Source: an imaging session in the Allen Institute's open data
# What a moving eye does to two areas of mouse visual cortex

The mouse in this session performed its task poorly, but it moved its eyes 675 times, and those movements exposed a difference between two neighbouring visual areas. In primary visual cortex (V1), a gaze shift of a few degrees could switch a neuron off while the same picture kept flashing. In the lateromedial area (LM), one step further along the pathway, the pattern evoked by a picture tolerated shifts two to three times as large. Yet LM also held most of the cells that reported the movements themselves. One of them fired with nine of every ten eye movements while the screen was blank.

## The circuit and the animal

V1 receives the retinal image through the thalamus, and each of its neurons analyses a small patch. LM pools the output of V1 and has larger receptive fields. Both areas also receive input from the pulvinar, a thalamic nucleus that carries signals about the animal's own movements.

The Allen Institute imaged 322 excitatory neurons for 75 minutes in one adult female mouse. There were 176 in V1 at a depth of 280 µm, 114 in "upper LM" at 275 µm and 32 in "deep LM" at 365 µm. The first two fields probably lie near the border of layers 3 and 4, and the third near the top of layer 5. The cells made the calcium indicator GCaMP6f, so firing appears as a brief percentage rise in fluorescence (ΔF/F), here corrected for the glow of surrounding fibres.

For an hour, one of eight natural pictures flashed for a quarter of a second every three-quarters of a second. The head-fixed mouse earned water by licking when the picture changed, and occasionally a flash was omitted. This was only its second session with these pictures. Five minutes of grey screen preceded and followed the task, and a repeated film ended the session.

The mouse caught 31 of 51 changes in the first twelve minutes and only 32 of 264 afterwards. It was not drowsy: it ran for 89% of the task, averaging 31 cm/s. In one restless four-minute spell its pupil widened by about 6%, its saccades (rapid eye movements) rose from 6 to 25 a minute, and it did not lick once.

The median horizontal saccade was about 7°. All angles are estimated from the size of the eye in the video, and "left" and "right" refer to the camera's view. Measurements below come from this one session; other work is marked as such.

## A few LM cells report saccades

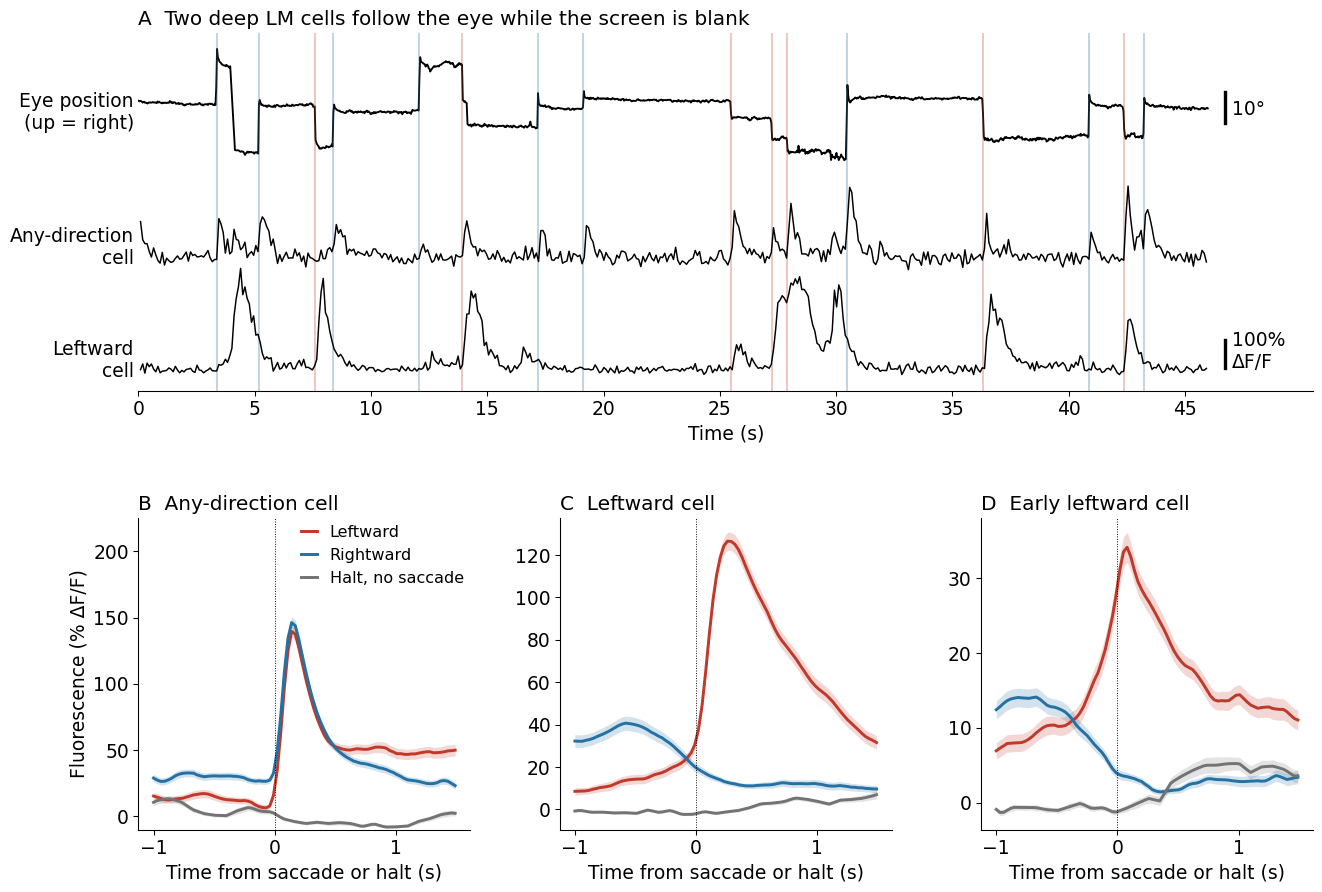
Twelve cells responded to saccades both during the task and on the grey screen: 1 of 176 in V1, 6 of 114 in upper LM and 5 of 32 in deep LM. Ten responded weakly, by 2–19% on average. The other two, both deep, were remarkably dependable (panel A, where red and blue lines mark leftward and rightward saccades).

One signalled that the eye had moved, in either direction. On the grey screen it responded to 148 of 162 saccades, and 89% of its large calcium transients there followed a saccade. Its signal was halfway up 70 ms after the movement and peaked near 150% (panel B). It also responded to five of the pictures.

The other signalled which way. On grey it responded to 70 of 72 leftward saccades and 3 of 90 rightward ones, and no picture drove it (panel C). Its preference was shared: all twelve cells responded to leftward saccades, and only one to rightward ones as well. The mesh of surrounding fibres showed the same ordering by area and depth as the cell bodies. Leftward saccades on grey brightened it by 0.3% in V1, 1.1% in upper LM and 2.0% in deep LM, whereas rightward ones gave about 0.5% in all three.

Braking is an obvious rival explanation, because 88% of leftward saccades came when the mouse was nearly stationary, against 18% of rightward ones. But the leftward cell, whose mean response was 91%, did nothing at 209 halts without a saccade. It still gave about 50% for the 20 leftward saccades made while running. Jolts of the brain that came without saccades gave under 2%.

A third deep cell began to rise about 0.2 s before leftward saccades (panel D), too early to be caused by that saccade's sweep of the image. The brain began to shift slightly at about the same time. In other work, head-fixed mice start trying to turn their heads 100–200 ms before spontaneous saccades (Zahler and colleagues, 2021). This cell, and perhaps the other leftward cells, may therefore follow the whole effort to turn, which was not measured.

One likely source of these signals is the pulvinar, which is known to deliver direction-specific saccade signals to V1 even when the retinas are silenced (Miura and Scanziani, 2022). A large imaging survey also found saccade responses more often in deep excitatory cells, with a roughly fivefold bias towards saccades directed away from the nose (King and colleagues, 2023). Whether "leftward" here is that direction is unknown. A lit screen has edges, so a visual contribution to the two strong cells remains possible. The near absence in V1 applies to one depth and to signals large enough for calcium imaging; electrodes find many more such cells there.

## V1 responses depend on where the eye rests

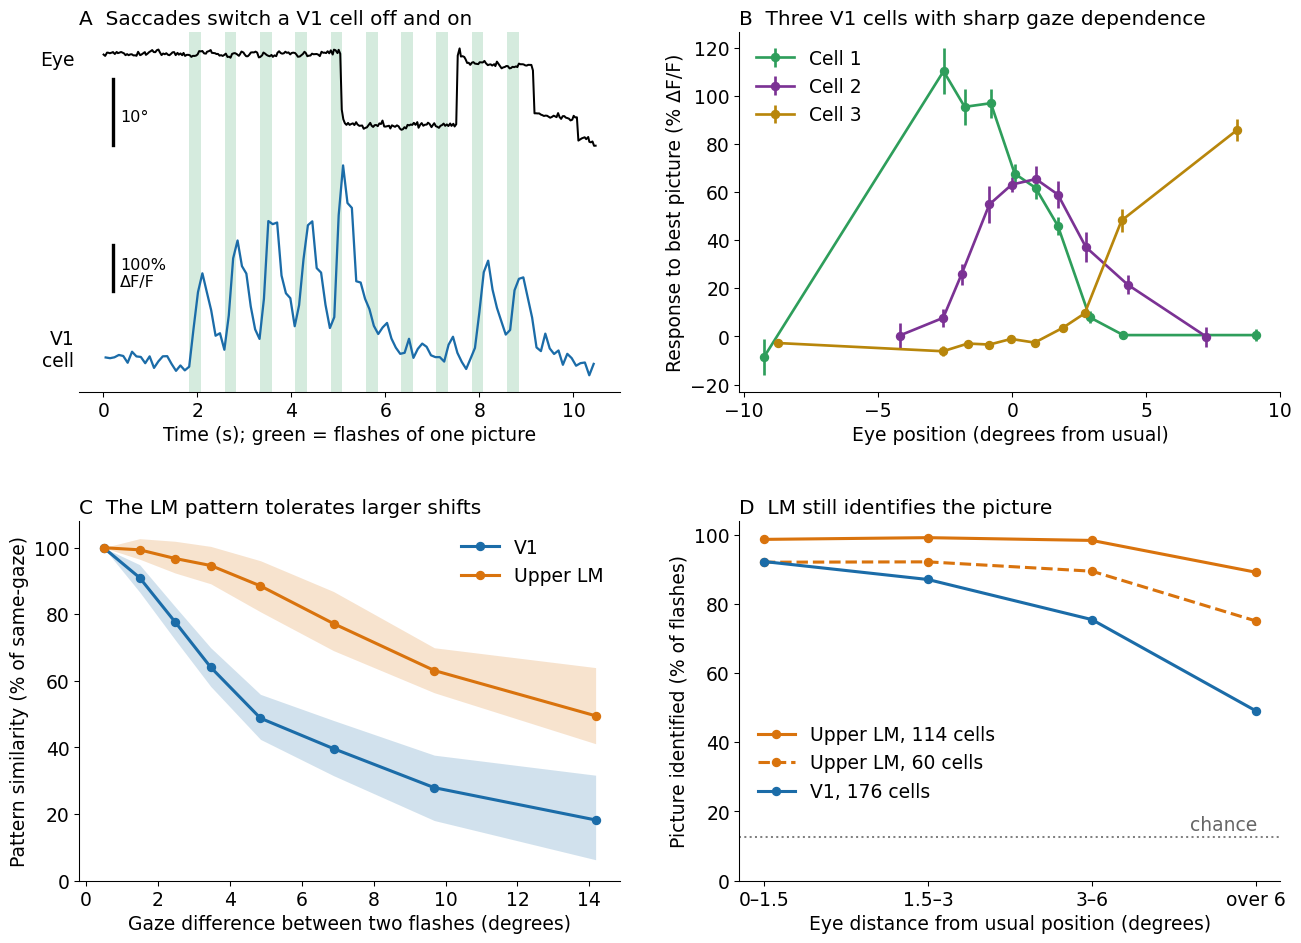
Between saccades the eye rested in slightly different places. It was more than 2° from its usual position on about a third of flashes, and for many V1 cells that was enough to matter. The cell in panel A answered five flashes in a row, fell silent when the eye jumped, and resumed when the eye came back. The sharpest cells went from a strong response to almost none over about 3–5°, each at its own position (panel B).

Of 130 V1 cells driven by the pictures, 77 (59%) had responses that depended reliably on gaze. Picture identity alone predicted an average of 6% of these 130 cells' flash-to-flash variance on held-out trials, and adding gaze raised that to 9%. For the 26 most strongly driven cells the figure rose from 21% to 28%. Most of the variance, which includes measurement noise, remained unexplained. Running speed, pupil size, brain motion and elapsed time gave no average improvement, and the gaze effect survived allowing for them.

Saccades in the middle of a run of identical flashes provided a natural experiment. The cells' gaze preferences, measured at other times, predicted which V1 cells would rise and which would fall. Prediction and outcome correlated positively for 70 of 71 such saccades, with a median correlation of 0.39.

The simplest mechanism is that a small receptive field slides onto or off an edge or patch of texture. An internal eye-position signal that scales responses could also contribute, since it would look similar in cells that answer only one or two pictures. In either case, part of what looks like unreliability in V1 is an orderly consequence of where the eye points.

## LM holds the picture steadier

LM cells were not immune to gaze. In upper LM, 30 of 76 picture-driven cells (39%) depended on it, and saccades changed the population predictably there too. But the effect was small beside the picture signal. In the 34 most strongly driven cells, adding gaze raised the explained variance only from 39% to 40%.

The difference is clearest in the pattern across cells (panel C). The weak correlation between patterns evoked by two flashes of the same picture fell by half with a gaze difference of about 5° in V1, but needed 9–14° in upper LM, depending on the measure. At 5°, upper LM retained 88% of its similarity and deep LM 83%. The contrast at 5° held when the mouse was running on both flashes. Time mattered far less: with gaze matched, V1 patterns 30–60 minutes apart were only about a tenth less alike than patterns a few minutes apart.

A linear readout trained with the eye near its usual position identified the picture from V1 on 92% of held-out flashes. With the eye more than 6° away, it managed 49%. For upper LM the figures were 99% and 89% (panel D). Many off-centre flashes came when the mouse had slowed, but a gap remained during running, at 65% against 93%. LM's advantage was not just a stronger signal, because random sets of 60 LM cells matched V1's 92% at the centre and still scored 75% off centre.

Nor did LM gain its tolerance by responding to everything. In about three-quarters of the strongly driven cells of both V1 and upper LM, only one picture reached half the best response. Selectivity combined with tolerance is what one expects if each LM cell pools V1 cells that prefer similar features at neighbouring positions. That wiring is an inference. Each area was sampled at one site, and the two sites may have viewed differently textured parts of the pictures. The V1 cell bodies were also smaller, so that field may lie further into layer 4.

## Missed changes still reach LM

A new picture evoked about twice the response of a well-repeated one: 1.9 times in V1, 2.1 in upper LM and 1.7 in deep LM. By the second flash, picture for picture, both V1 and upper LM were down to about 1.3. This is the usual signature of adaptation to a specific stimulus, probably involving depression of recently used synapses.

A saccade brings fresh V1 cells into play, so it might be expected to imitate a change. It did so only in part. The first flash after a saccade evoked about 40% more activity in both V1 and upper LM, allowing for running, gaze and pupil. But saccades on a blank screen were followed by rises equivalent to about 30%, which leaves little to attribute to release from adaptation. The mouse was not fooled either, licking after only 1 of 230 such flashes.

Its many misses were not failures to encode the picture. Upper LM identified the new picture on 99% of missed changes, as it did on rewarded ones, and its response still doubled. V1 responded about 20–40% more strongly before successful licks once picture, time and state were allowed for, although both the size and the reliability depended on the measure. Success varied from 5% to 38% between pictures, with no clear relation to how strongly each drove these cells.

The body often registered what the tongue did not. On changes without a lick, the running mouse slowed by 9 cm/s, against 1 cm/s on ordinary repeats. A fifth of misses drew a lick just after the deadline, ten times the background rate. Above 45 cm/s the mouse caught only 6% of changes, against 24% at lower speeds. The bottleneck may have lain in abandoning a fast run within three-quarters of a second, or in a waning will to do so.

## Stopping and drinking quieten both areas

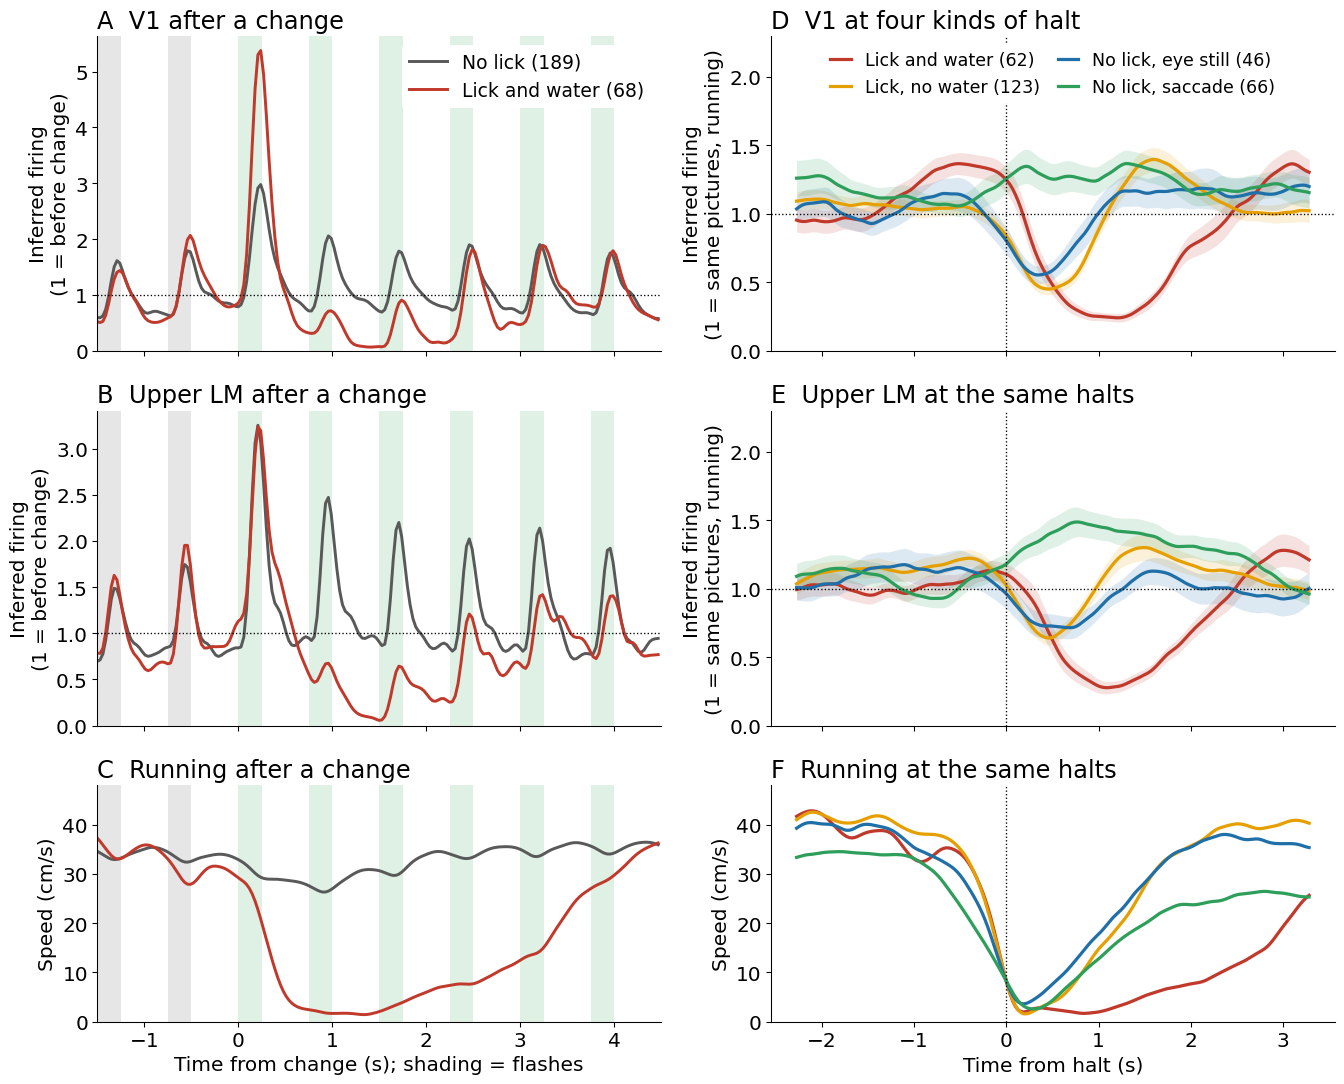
After the 68 rewarded changes, five of them with free water, the initial burst gave way to a deep lull (panels A–C). From about 0.85 to 2.35 s after the change, firing inferred from the calcium signal fell to 33% of its earlier level in V1, 34% in upper LM and 43% in deep LM. After changes without licks it was at or above the earlier level. The lull was widespread, with 269 of 322 cells less active than after unlicked changes, and it appeared for all eight pictures. Flashes still evoked responses, but activity between them nearly vanished. Activity had largely recovered by about three seconds.

The mouse stopped to drink, and stopping accounts for part of the lull (panels D–F). At 46 halts with neither a lick nor a saccade, firing dipped to 57% in V1 and 74% in upper LM of what the same pictures evoked during running. At 123 halts with unrewarded licks it dipped only slightly further, to 48% and 68%. Both dips ended in about a second as the mouse ran on. Halts with a saccade were different: at 66 of these, firing stood about 30% above the running level.

Drinking brought a longer stop and a deeper fall, to 25% in V1 and 29% in upper LM at its lowest. Stillness alone seems insufficient for that, since on the 25 flashes when the mouse stood without licking or moving its eyes, firing stayed at 67% and 80%. Braking also displaced the brain, but the lull was deepest after the displacement had nearly halved. The surrounding fibres, which small shifts of focus should hardly affect, dimmed too. Both facts argue against a focusing artefact.

The suppression therefore seems to begin with stopping and to deepen with drinking. The pupil narrowed by about 6% during drinking. One guess is a brief withdrawal of the cholinergic and noradrenergic drive that accompanies running; sustained licking or the reward might add inhibition of its own.

## Some cells fill the gaps between pictures

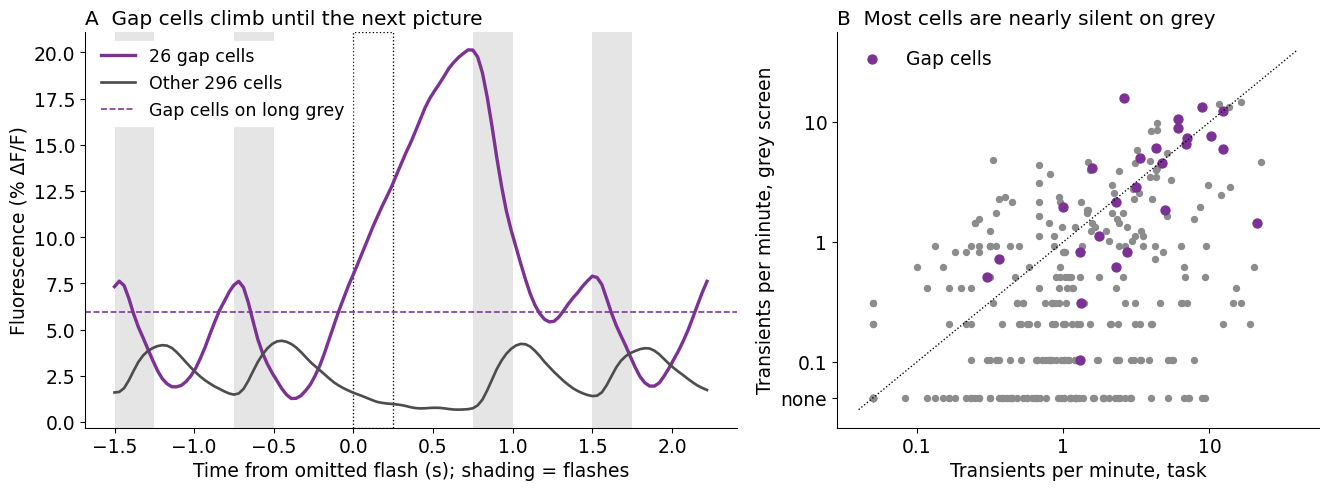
Most cells went quiet when a flash was omitted, but 26 (8%) became more active: 9 in V1, 15 in upper LM and 2 in deep LM. They could be mistaken for detectors of a broken expectation, but their timing suggests something simpler. Their fluorescence began to rise about 0.4 s before each flash was due, and an ordinary flash knocked it down again. When the flash failed to come, the same ramp continued, reaching 20% just as the next picture arrived (panel A). There was no sudden extra rise at the moment of omission.

The ramp depended on what the mouse was doing. It rose nearly three times as high during fast running as when the mouse was almost still. Omissions also made the running mouse brake, and when it did not, the ramp reached only about 60% of the height.

These gap cells were also unusually active on the long grey screen, with a median of about three transients a minute against 0.3 for other cells (panel B), and there too running raised their activity. They look like spontaneously active neurons that pictures hold down through inhibition. Simple release cannot be the whole explanation, because 24 of the 26 overshot their grey-screen level during an omission, and most still did when compared with running on grey. A rebound from inhibition could supply the excess, and so could anticipation of the next flash.

Inhibitory neurons of the VIP class are known to ramp in much the same way in this task when the pictures are familiar (Garrett and colleagues, 2020; Najafi and colleagues, 2025). Since they inhibit other inhibitory cells, they might be releasing these excitatory ones. They were not recorded here.

## Most cells are quiet, and few respond to nothing

The median cell produced 1.1 clear transients a minute during the task and 0.3 on grey. Eighty cells produced none in nearly ten minutes of grey. A typical transient rose by 66% and lasted just under half a second at half height, while the largest one in a hundred exceeded 560%. The busiest tenth of cells produced 43% of all transients. These events probably reflect bursts, with most single spikes going unseen.

An ordinary flash drew a clear transient from only 1.7% of V1 cells and 3.5% of upper LM cells. Averaged over the hour, 220 cells (68%) were driven by at least one picture, but just 19 gave a clear transient on more than half the flashes of their favourite. Such sparseness probably reflects narrow feature preferences combined with strong inhibition. Pupil size tracked little of the activity, with a median correlation magnitude of 0.05, although a mouse that almost never rested offered a narrow range of arousal.

Silence depended on what was shown. The film reliably drove 197 cells, including 67 of the 102 that no picture drove, and responding to pictures did not make a cell more likely to respond to the film. Only 32 cells (10%) were driven by neither pictures, film nor omissions. They were alive, giving a median of 0.6 transients a minute during the task, and were no noisier than the rest. About half showed some weaker relation to picture identity, gaze or saccades. That leaves 15 cells with no such relation, and cells that never fired would probably not have been found at all.

Taken together, the session suggests that LM has two ingredients for stable vision: a description of the picture that survives small gaze shifts, and a few cells that give notice that a shift has occurred. Whether the saccade cells help to produce that tolerance, or merely sit beside it, cannot be told from this recording.

